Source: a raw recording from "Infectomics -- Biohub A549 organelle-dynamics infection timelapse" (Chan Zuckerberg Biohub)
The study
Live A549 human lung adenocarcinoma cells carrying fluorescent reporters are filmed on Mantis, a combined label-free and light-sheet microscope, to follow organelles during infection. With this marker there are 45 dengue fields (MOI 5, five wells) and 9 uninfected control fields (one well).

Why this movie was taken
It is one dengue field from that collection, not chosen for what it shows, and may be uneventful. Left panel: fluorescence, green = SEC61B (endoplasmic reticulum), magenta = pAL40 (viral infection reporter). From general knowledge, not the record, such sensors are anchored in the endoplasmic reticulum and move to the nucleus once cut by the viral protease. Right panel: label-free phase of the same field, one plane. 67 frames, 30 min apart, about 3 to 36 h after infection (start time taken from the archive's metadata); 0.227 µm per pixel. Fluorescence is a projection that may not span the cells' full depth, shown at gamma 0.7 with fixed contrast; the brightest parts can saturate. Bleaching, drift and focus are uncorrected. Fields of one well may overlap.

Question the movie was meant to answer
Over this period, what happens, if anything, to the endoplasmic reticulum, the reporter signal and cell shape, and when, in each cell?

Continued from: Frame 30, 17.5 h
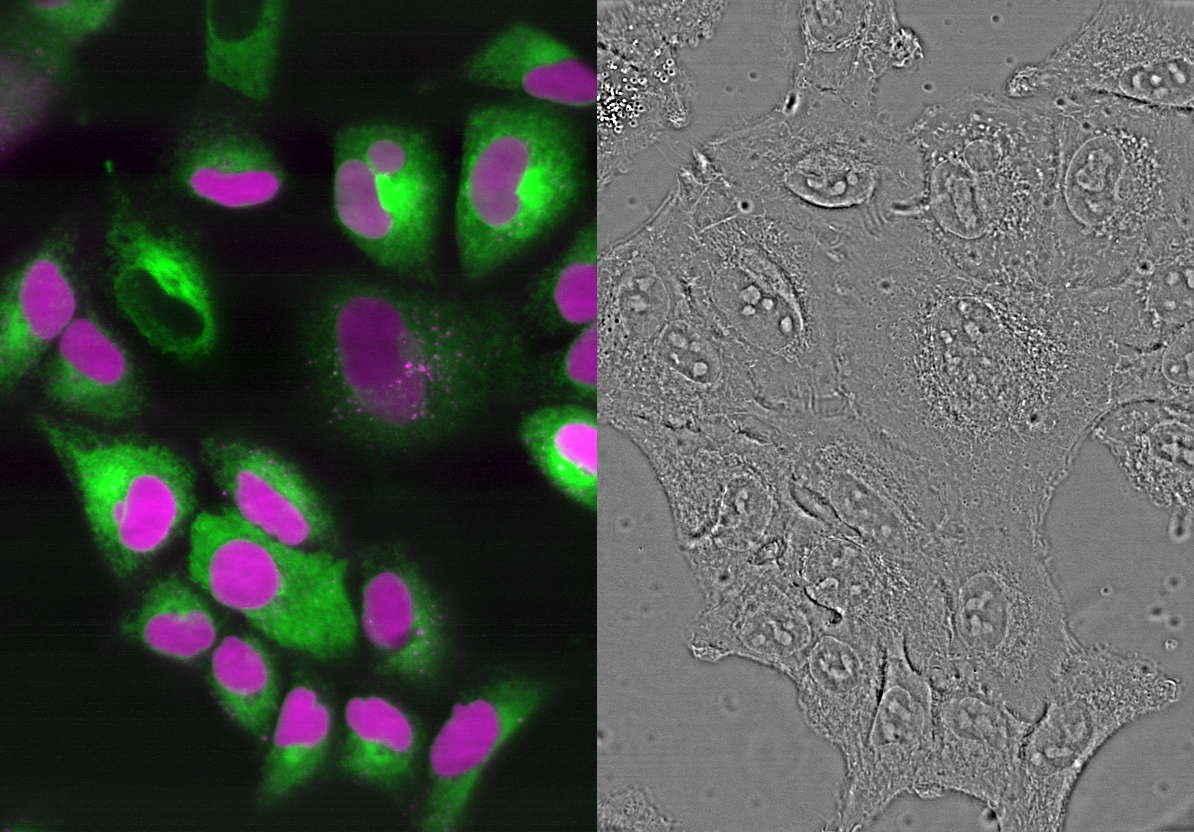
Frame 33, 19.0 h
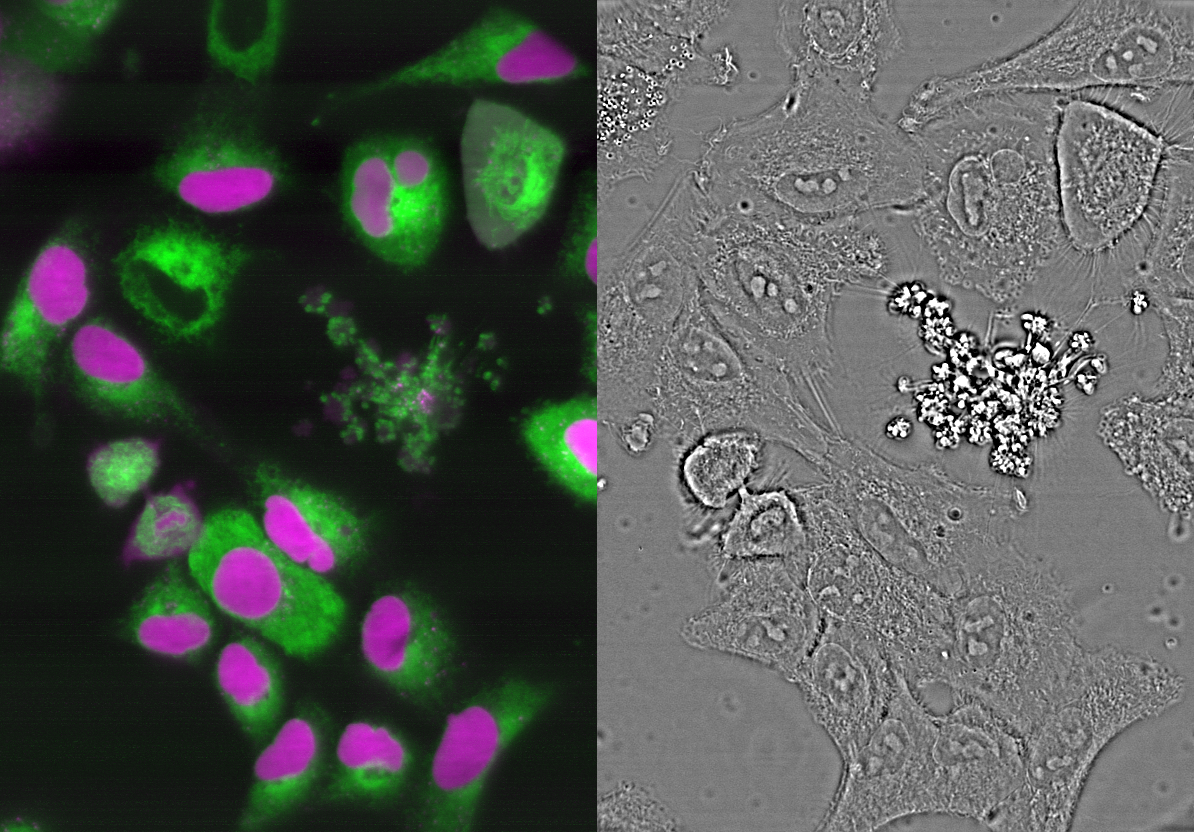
The large flat central cell dies abruptly, the first clear death here. It is still spread at 18.0 h; by 18.5 h it has contracted into a blebbing mass and lost its recognisable nucleus, and by 19.0 h its ER is split among clustered fragments and beaded extensions. This sequence strongly suggests apoptosis, though no caspase marker confirms it. Its nuclear reporter had roughly tripled between 7.5 and 16 h, which uninfected nuclei do not do, so it was probably infected; its signal stayed dim likely because this thin cell held little sensor. Infection-linked death is therefore possible, though one cell cannot separate it from bystander stress or an unrelated cause.

Meanwhile, two cells with strong nuclear reporter enter mitosis. The bright cell at the upper left of the lower group disperses its reporter at 18.5 h and is two small daughters by 19.0 h. The upper right cell with the kidney-shaped nucleus rounds on retraction fibres at 19.0 h, its reporter now cytoplasmic. Its dense ER did not block mitotic entry and loosens into a swirl, but mitosis reorganises all ER, so this says little about whether the mass was viral.

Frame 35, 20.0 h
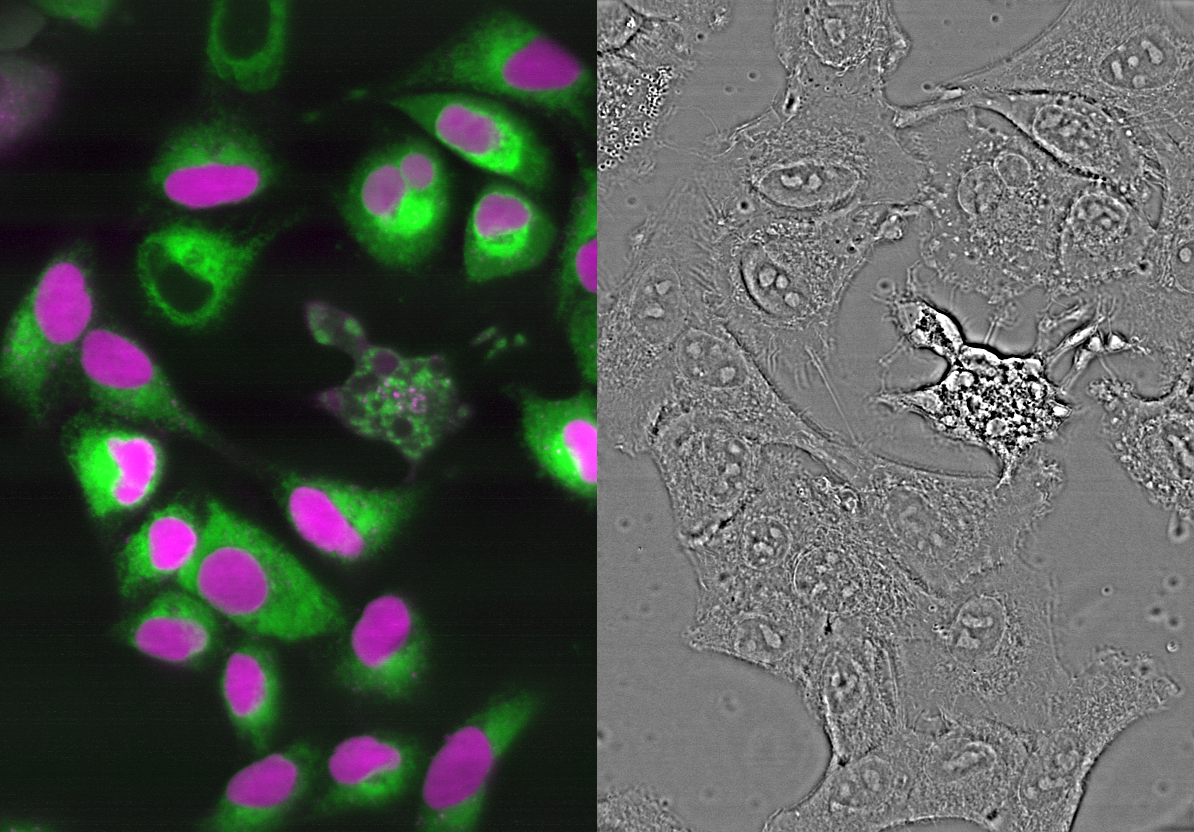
Both mitoses finish, and cells with strong reporter signal rebuild their nuclei and ER quickly. The upper right cell is two blebbing daughters at 19.5 h; by 20.0 h both have re-spread and reimported reporter. The lower-left pair reconcentrates it by 19.5 h, so this is redistribution of the soluble pool, not evidence of new cleavage. In three of the four daughters, dense ER already sits against one side of the nucleus, deeply indenting it in the upper member of the lower-left pair. Both mothers held a dense mass before dividing, so the daughters may inherit it or quickly regather it. Ordinary centrosome-Golgi crowding after division could do this, but so could viral ER concentrated before mitosis, and the shape alone cannot decide.

The fragmented central cell draws its blebs into a compact, vacuolated body, its ER now a coarse web with scattered reporter puncta. No nucleus is recognisable and fragments remain detached, so this is the consolidation of a dying cell rather than recovery.

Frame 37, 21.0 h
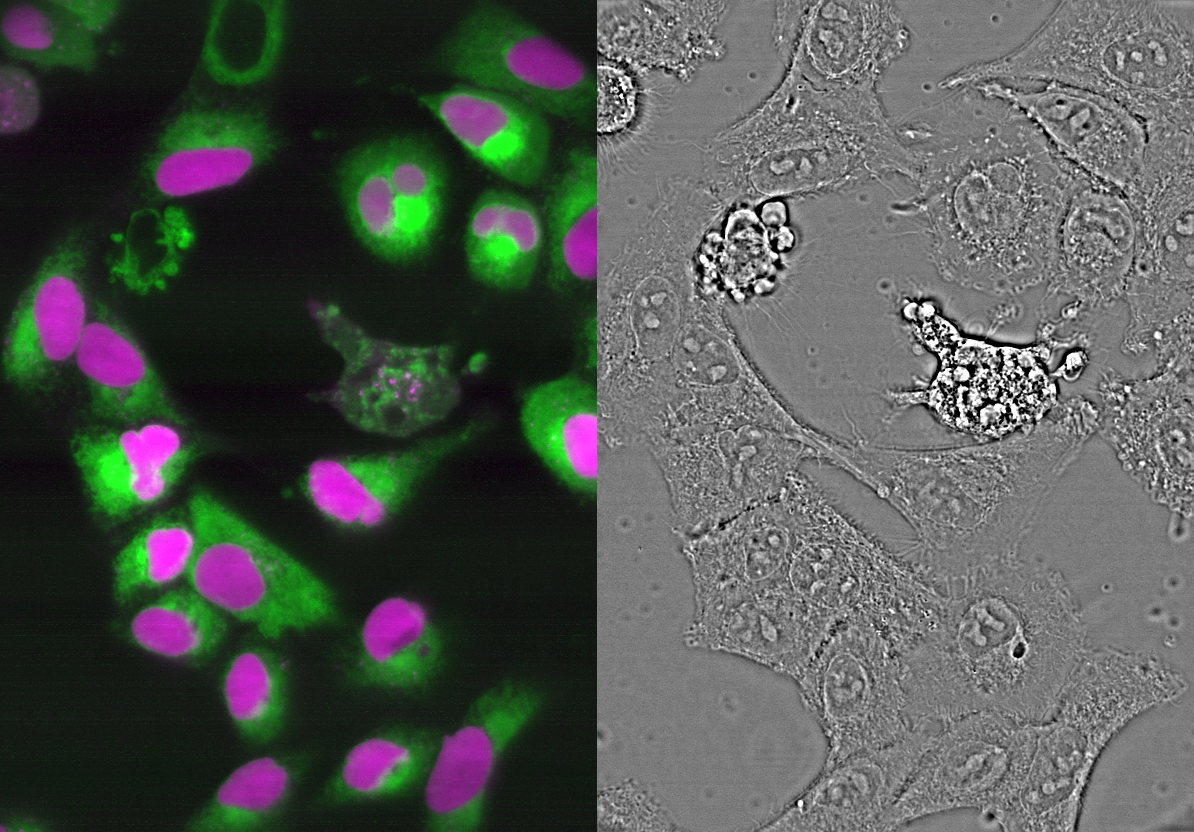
The bright SEC61B cell with the dark nucleus, next to the left cluster, abruptly collapses, probably by apoptosis. It is still attached with a spread ER network at 20.5 h, though a fan of retraction fibres suggests its edge is withdrawing. By 21.0 h it is a small mass of blebs, its ER gathered into globules around a dark, nucleus-like centre. Such coarse blebbing makes mitosis unlikely, but the right-edge cell's recovery means persistence must confirm death. This cell has shown no reporter anywhere, so it probably never carried sensor, and whether it was infected cannot be read. The central cell's ER signal keeps fading while its reporter puncta remain, supporting a dying cell.

In both upper-right daughters, perinuclear ER condenses into a denser, compact mass that bends the lower daughter's nucleus into a horseshoe. Continued compaction after re-spreading fits viral ER clustering better than brief post-mitotic crowding, though that is unproven. The upper member of the lower-left pair develops a deeply lobed nucleus beside its dense ER.

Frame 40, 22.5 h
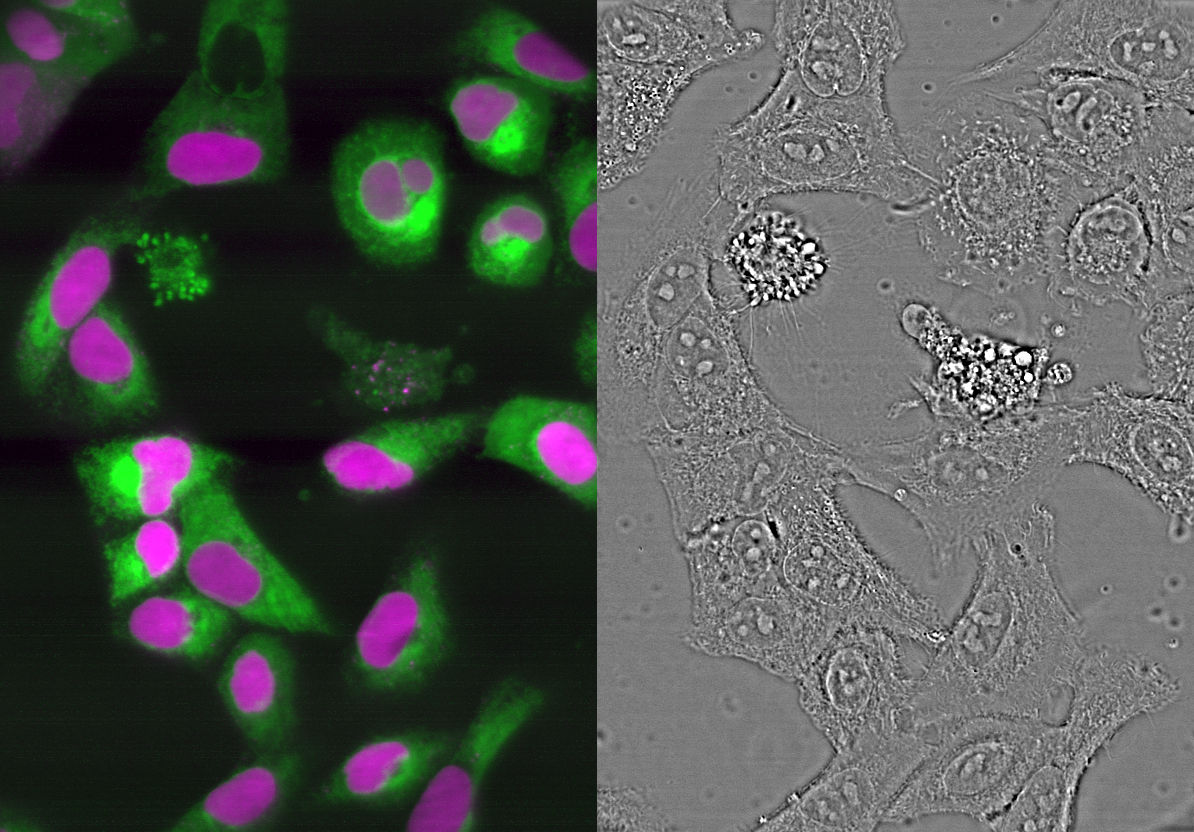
The fragmented central cell now loses membrane integrity, so it is dead. Between 21.0 and 21.5 h its diffuse reporter haze disappears, pale swollen blebs appear in phase and SEC61B weakens, while the puncta remain. This fits leakage of soluble contents, probably secondary necrosis after apoptosis.

The dark-nucleus cell does not recover. It stays rounded for 1.5 h, and its ER remains broken into globules, drawn into a ring at 22.0 h and pushed into blebs again by 22.5 h. Such changing blebs suggest actomyosin is still contracting, so it is probably at an earlier, unlysed stage of death.

Dense ER persists beside the indented nuclei of both upper-right daughters, the divided-nucleus cell and the upper lower-left cell. The broad cell beside that last one has nuclear reporter yet evenly spread ER, so clustering and reporter do not match cell for cell. At the upper-left edge, a rounded cell re-spreads and regains nuclear reporter, probably leaving mitosis.

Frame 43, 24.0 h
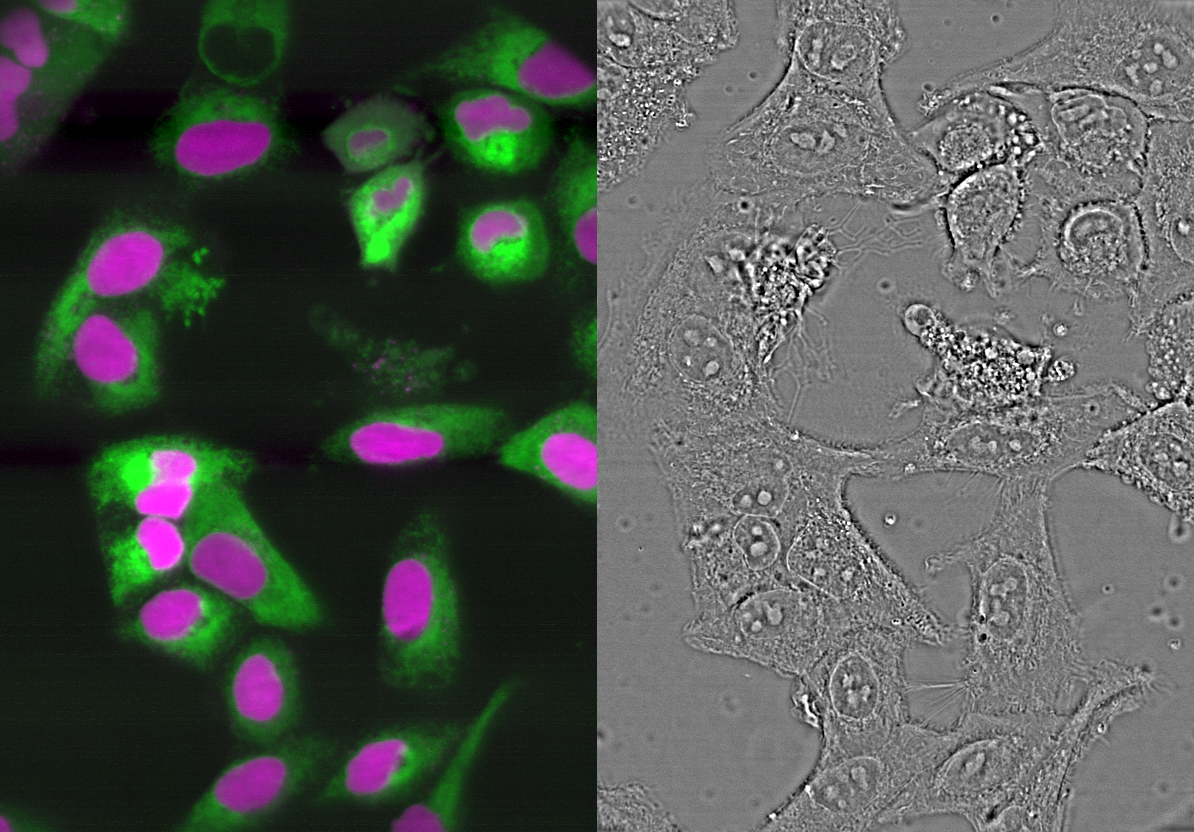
The upper cell with the divided nucleus passes through mitosis. It rounds on retraction fibres by 23.0 h with its reporter spread through the cytoplasm, lines up a metaphase plate in phase at 23.5 h, and is two cells with reporter back in their nuclei by 24.0 h. Its lobed nucleus therefore did not prevent chromosome alignment or division.

Its dense ER remains a recognisable mass beside the chromosomes, and the lower daughter apparently inherits most of it, along with much brighter SEC61B. Persistence when the rest of the ER reorganises suggests a cohesive structure. Viral ER compartments would fit, and the bright cells of the uninfected fields compared show looser ER without so bounded a mass, but stacking from SEC61B overexpression is not excluded.

In the upper lower-left cell, the nucleus constricts into nearly separate lobes beside a sharply bounded ER ball, without mitotic rounding, so this is probably nuclear deformation. The collapsed dark-nucleus cell loosens and extends irregular processes, but its ER stays clumped, so it has not recovered. The dead central cell fades further.

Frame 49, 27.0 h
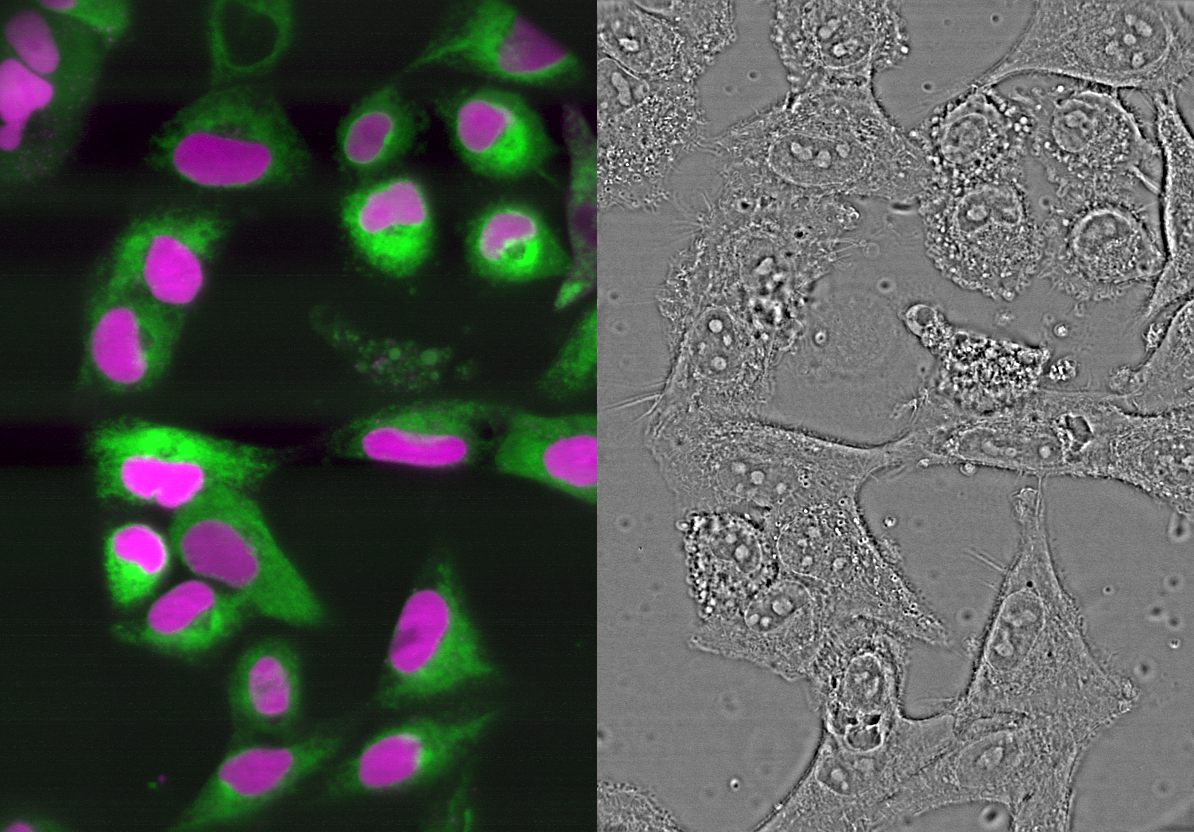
The collapsed dark-nucleus cell ruptures, so its death is now clear. A large, smooth bubble balloons from it at 25.5 h and becomes paler and wider by 26.0 h, which fits membrane failure and secondary necrosis, as in the central cell. Its SEC61B globules fade from 24.5 h and are lost to view by 26.0 h, but the residue may simply have shifted out of the imaged depth; it stays by the living left cluster.

The upper lower-left cell recovers its nuclear form: the constricted lobes become one bean-shaped nucleus by 25.5 h, and its ER ball broadens into a band. That supports deformation by a movable ER mass over nuclear fragmentation. Its sibling contracts and blebs from about 26.0 h, keeping very bright nuclear reporter and visible nucleoli. Early death is possible, but such blebbing has reversed here before.

The divided-nucleus cell's daughters re-spread, with ER still massed against the lower one's nucleus. Large vacuoles appear by 26.5 h in the elongated middle cell and a small lower cell. In the middle cell they lie where SEC61B is sparse, which leans toward endocytic vacuoles, but swollen ER cannot be excluded.

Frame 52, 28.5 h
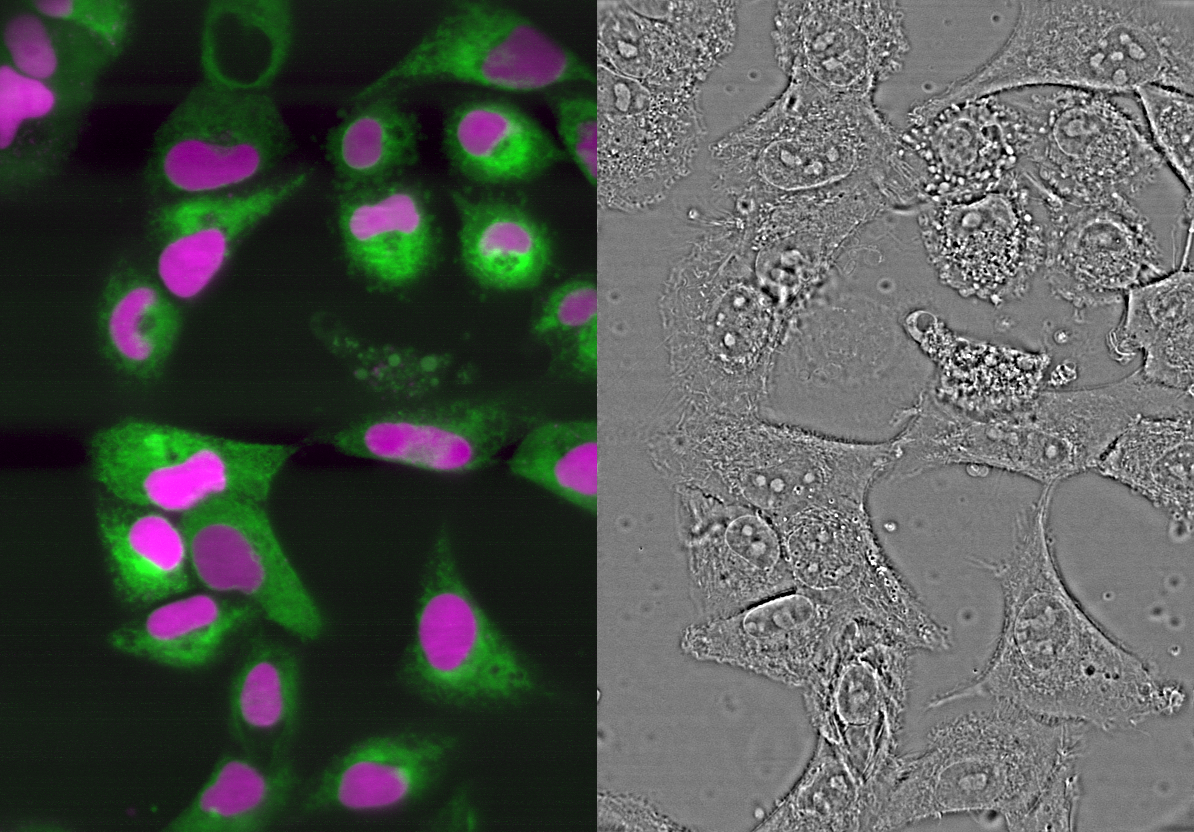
The contracted sibling in the lower-left group recovers, so its blebbing was not early death. It is still blebbed at 27.5 h but flat and smooth-edged by 28.0 h, with an enlarged, intact nucleus and undiminished nuclear reporter. In its upper neighbour, the ER band spreads into a nearly even network by 28.0 h as the nucleus lengthens. A dense perinuclear ER mass there was therefore reversible, even with strong reporter, so it is not a fixed structure; if it holds viral membrane, that membrane can loosen.

The opposite trend appears elsewhere. The divided-nucleus cell's daughters develop coarser surface blebs, and the lower daughter's nucleus flattens against its ER mass; the left cluster's lower nucleus curls into a crescent around a dark-centred ER region, perhaps the centrosome-Golgi area.

The large vacuoles are gone from the elongated middle cell by 27.5 h and from the small lower cell by 28.0 h, so they were transient, whatever their origin. A right-edge cell rounds on retraction fibres at 27.5 h, then re-spreads, probably after mitosis.

